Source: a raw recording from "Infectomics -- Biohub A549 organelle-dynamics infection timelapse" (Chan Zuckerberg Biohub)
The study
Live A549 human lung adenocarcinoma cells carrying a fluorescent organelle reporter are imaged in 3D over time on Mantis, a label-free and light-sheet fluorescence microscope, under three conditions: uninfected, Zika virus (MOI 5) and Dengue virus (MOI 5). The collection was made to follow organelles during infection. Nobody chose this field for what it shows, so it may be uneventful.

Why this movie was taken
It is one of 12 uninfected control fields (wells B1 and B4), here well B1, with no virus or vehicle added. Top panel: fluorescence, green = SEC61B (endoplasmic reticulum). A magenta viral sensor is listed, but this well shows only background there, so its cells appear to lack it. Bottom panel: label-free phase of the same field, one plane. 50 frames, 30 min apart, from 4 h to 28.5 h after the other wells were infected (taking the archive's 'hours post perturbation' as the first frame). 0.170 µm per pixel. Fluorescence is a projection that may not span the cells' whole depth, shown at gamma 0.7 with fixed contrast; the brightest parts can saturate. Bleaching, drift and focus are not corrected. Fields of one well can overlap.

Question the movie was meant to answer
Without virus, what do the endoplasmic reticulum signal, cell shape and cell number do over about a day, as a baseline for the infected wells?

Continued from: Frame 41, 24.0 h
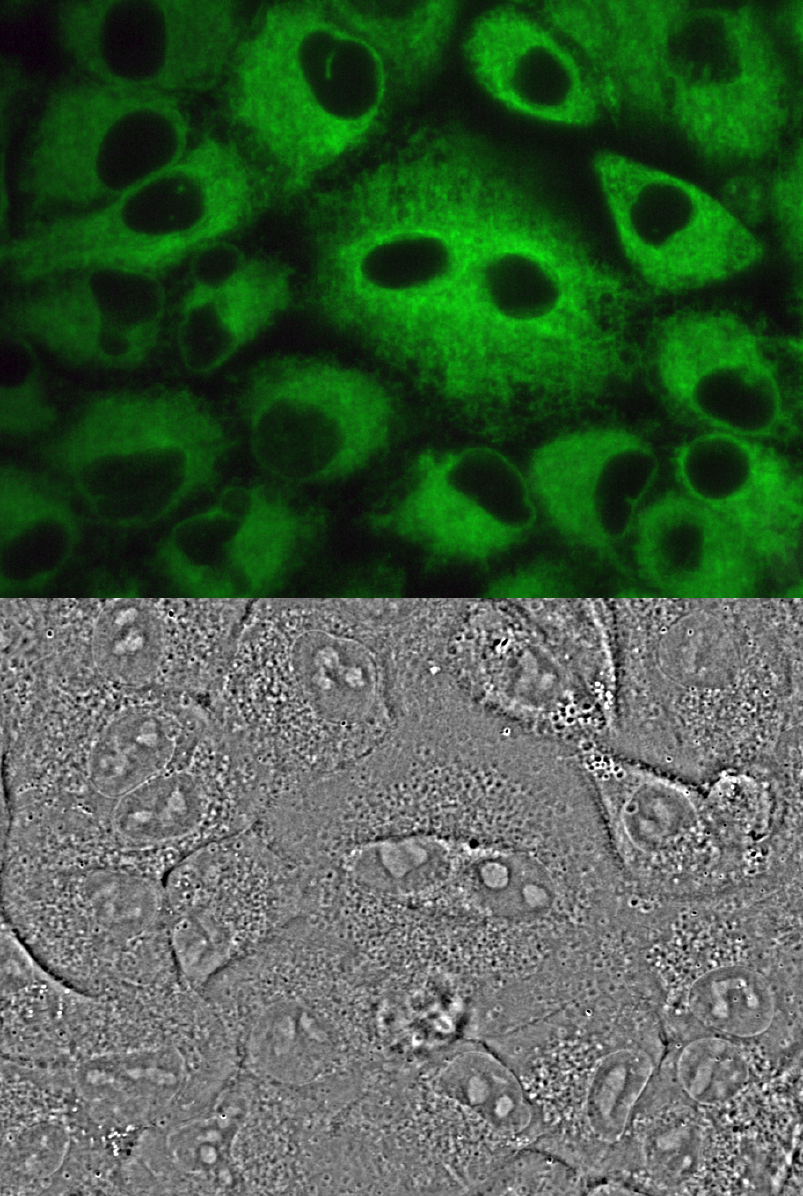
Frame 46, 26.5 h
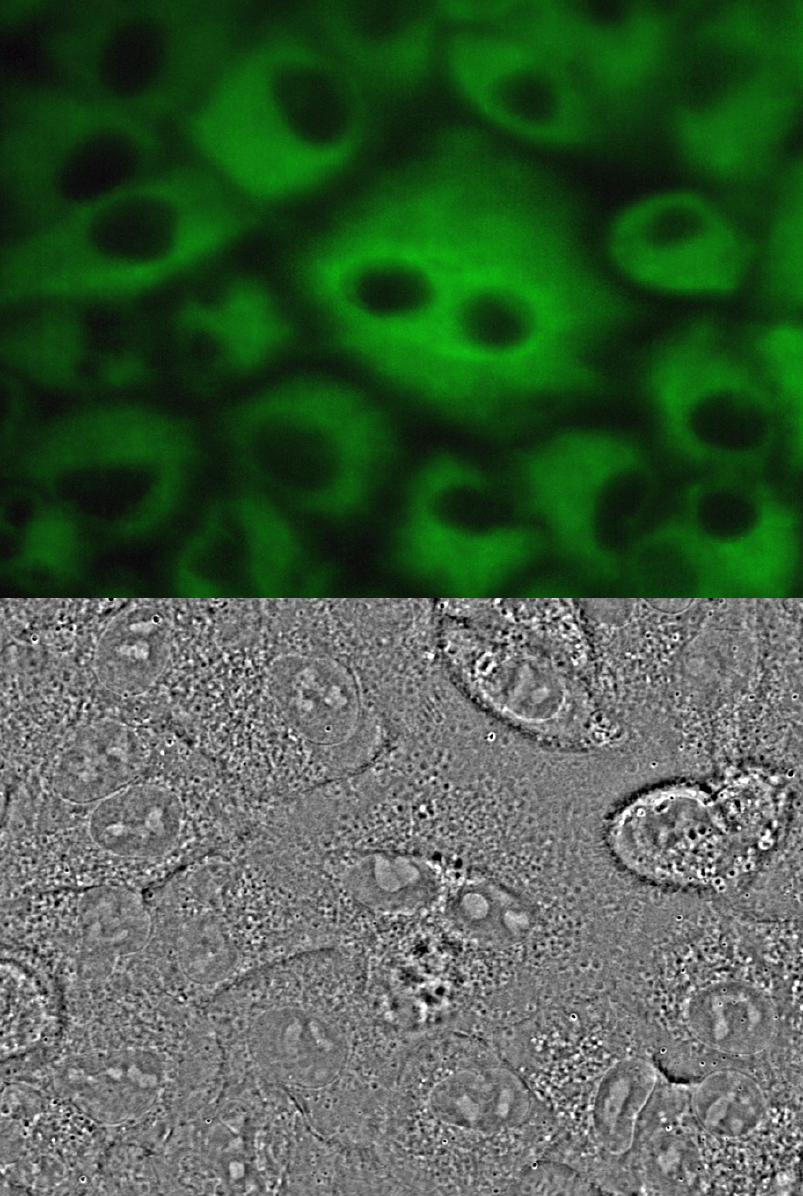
The lower granular daughter at upper right loses its hold on its sister and contracts. At 24.0–24.5 h a granule-filled process still reaches the sister's tip. By 25.0 h only a thin thread remains and the cell is compact with thick phase edges, as expected if actomyosin tension pulls the cell in once adhesions fail. SEC61B still outlines a smooth nucleus at 25.5–26.0 h, so this is not renewed mitosis. Its respreading was therefore temporary; the studded body stays attached.

A lower-left edge cell goes through mitosis and has almost certainly divided. Its nucleus, clear at 24.0 h, is lost from view by 24.5 h; at 25.0 h the cell is round with a bar of condensed chromosomes and a matching SEC61B-poor zone. By 25.5 h it is flattening, and SEC61B rims one larger and one smaller nuclear compartment. No boundary is resolved between them, so they could belong to one daughter, the smaller being a lobe or micronucleus, with its sister beyond the edge, or to two overlapping daughters. Another thick-edged cell appears at the left edge by 26.5 h, its cause unclear.

The debris drifts toward the central cell's nuclei, and SEC61B specks appear near it at the higher 25.5 h level, again favouring fragments on top. Defocus at 26.5 h hides ER texture.

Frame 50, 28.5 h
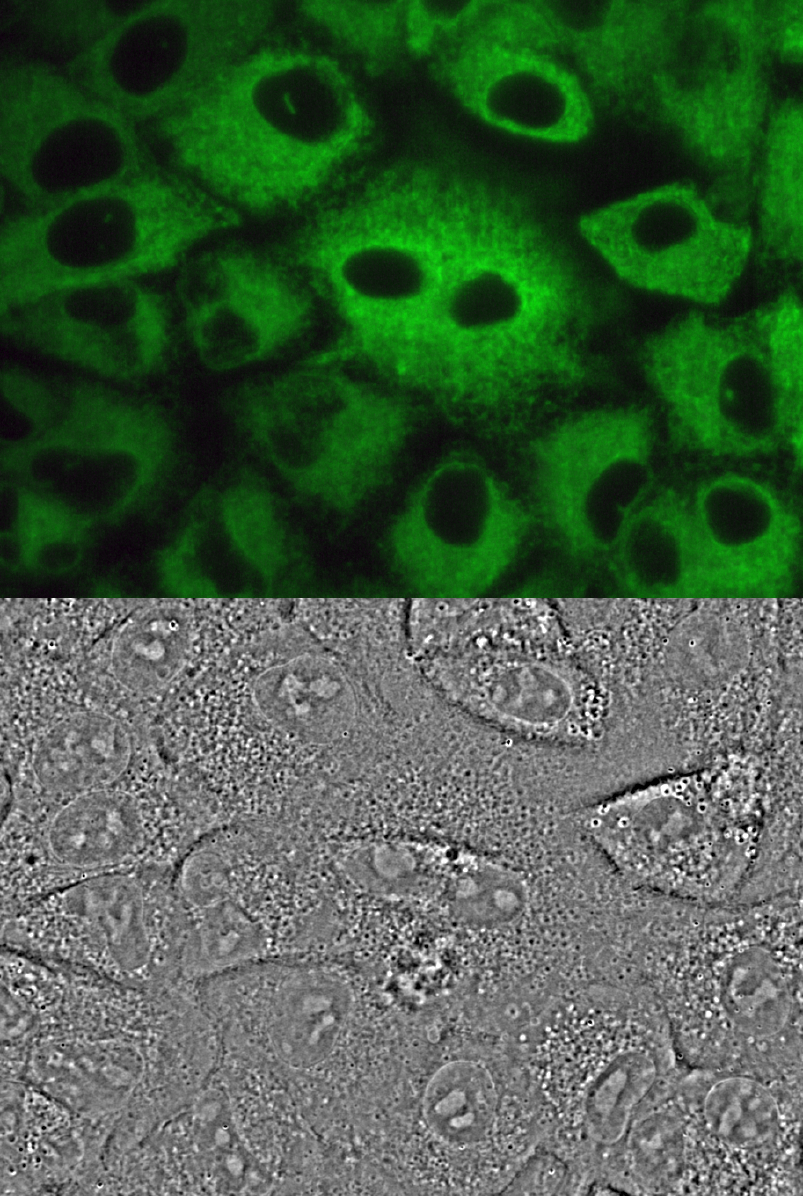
The lower granular daughter regains spread contacts: between 26.5 and 27.0 h it changes from a rounded body to an angular cell, probably through new adhesions and protrusions, and then holds that shape. Its nucleus stays intact and the studded body remains attached. The thick-edged left-edge cell flattens without a visible division, although its outline is cut off.

With focus restored, envelope folds become clearer. The top cell's intranuclear SEC61B line has lasted the whole movie. In a lower-right nucleus, an inward tongue at 27.5 h becomes an isolated spot as sampling rises, fitting a tubular invagination. The indented nucleus at bottom centre becomes smooth and oval, probably by relaxing and turning. The left-hand right daughter keeps two compartments.

Over this day several cells divided, but the binucleate central cell did not. Perinuclear ER, spread shapes and contacts recover after divisions and contractions, and no sustained ER remodelling is evident; sampling height remains the main confounder when comparing infected wells.

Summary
In these uninfected A549 cells, the ER forms a dense perinuclear mass that thins into peripheral tubules and is continuous with the nuclear envelope. From 4 to 10 h the sheet shifted and reshaped without a visible division. The lower-left cell was in mitosis at 10.5 h and had divided by 11.0 h, and a probable division followed at lower right around 12.5 h. The upper-right granular cell rounded by 16.0 h and split by 16.5 h. Two cells at the lower-right and top edges probably divided at 17.5–18.5 h, two divisions were clear by 19.5–20.0 h, and a lower-left edge cell went through mitosis around 25 h. In the best-seen divisions, SEC61B was kept away from the chromosomes, then rimmed them as nuclei reformed and cells respread, mostly within one to two hours. One granular daughter contracted by 25.0 h and regained angular, spread contacts by 27.0 h. The binucleate central cell stayed in interphase. Apparent ER loss (7.0, 17.0 and 22.5 h) and expansion (8.0–9.0 h) mostly followed sampling height: signal dips at the same times in other control fields, including another well.

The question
Partly answered. ER organisation has a usable baseline: perinuclear ER and nuclear rims persist from 4.0 to 28.5 h, with temporary mitotic reorganisation (10.5–25.5 h) and no sustained remodelling. SEC61B brightness does not. The central cell starts saturated, and its brightest ER falls steadily to about 60% of the display maximum by 28.5 h. Bright-cell signal also falls in two other fields of this well (by about a quarter and a half) but by only about a tenth in one field of another control well, so bleaching, expression, focus and cell mix cannot be separated. Cells mostly stay spread, with reversible rounding and contraction (16.0, 25.0–27.0 h). Four divisions are clear (10.5–11.0, 16.0–16.5 and two at 19.5–20.0 h) and about four more are probable, mostly at the field edges, so proliferation continues; edge crossings prevent an exact net count. Debris and a blebbing body suggest some death, unproven.

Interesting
1. Newly built nuclei are often lobed. The left-hand cell with several nuclear compartments divided by 20.0 h; its right daughter still has two at 28.5 h, and its left daughter keeps a lobe joined by a neck. Chromosomes in micronuclei tend to missegregate again at the next division in PtK1 cells (PMC6505630), so the shape could be perpetuated. But the lower-left cell that divided at 10.5 h had a smooth nucleus in view and still left a daughter with a compartmented one, so lobing may simply be common at mitotic exit here. Its cause is unknown. Chromatin, lamin and centromere labels with lineage tracking in 3D would test it.

2. The top cell's intranuclear SEC61B line recurs from 4.5 h to the end whenever its nucleus is in focus, at times reaching the nuclear rim, and a lower-right nucleus shows a tongue that becomes a spot at 27.5–28.5 h. These are probably stable envelope invaginations, which in other cells can release ER calcium into the nucleus (PMC9243388). I am fairly confident of folds but have no evidence of function. Full z-stacks, lamin labelling and electron microscopy would establish the structure; nuclear calcium imaging would test function.

3. The binucleate cell does not divide for 24.5 h while several neighbours do, although others, such as the top cell, do not divide either. It could be arrested, perhaps polyploid, or simply cycling slowly; one cell cannot decide. Drug-induced multinucleate A549 cells can rest for months and then divide again (PMC6199859). FUCCI, p53/p21 staining, DNA content and longer imaging would distinguish these.

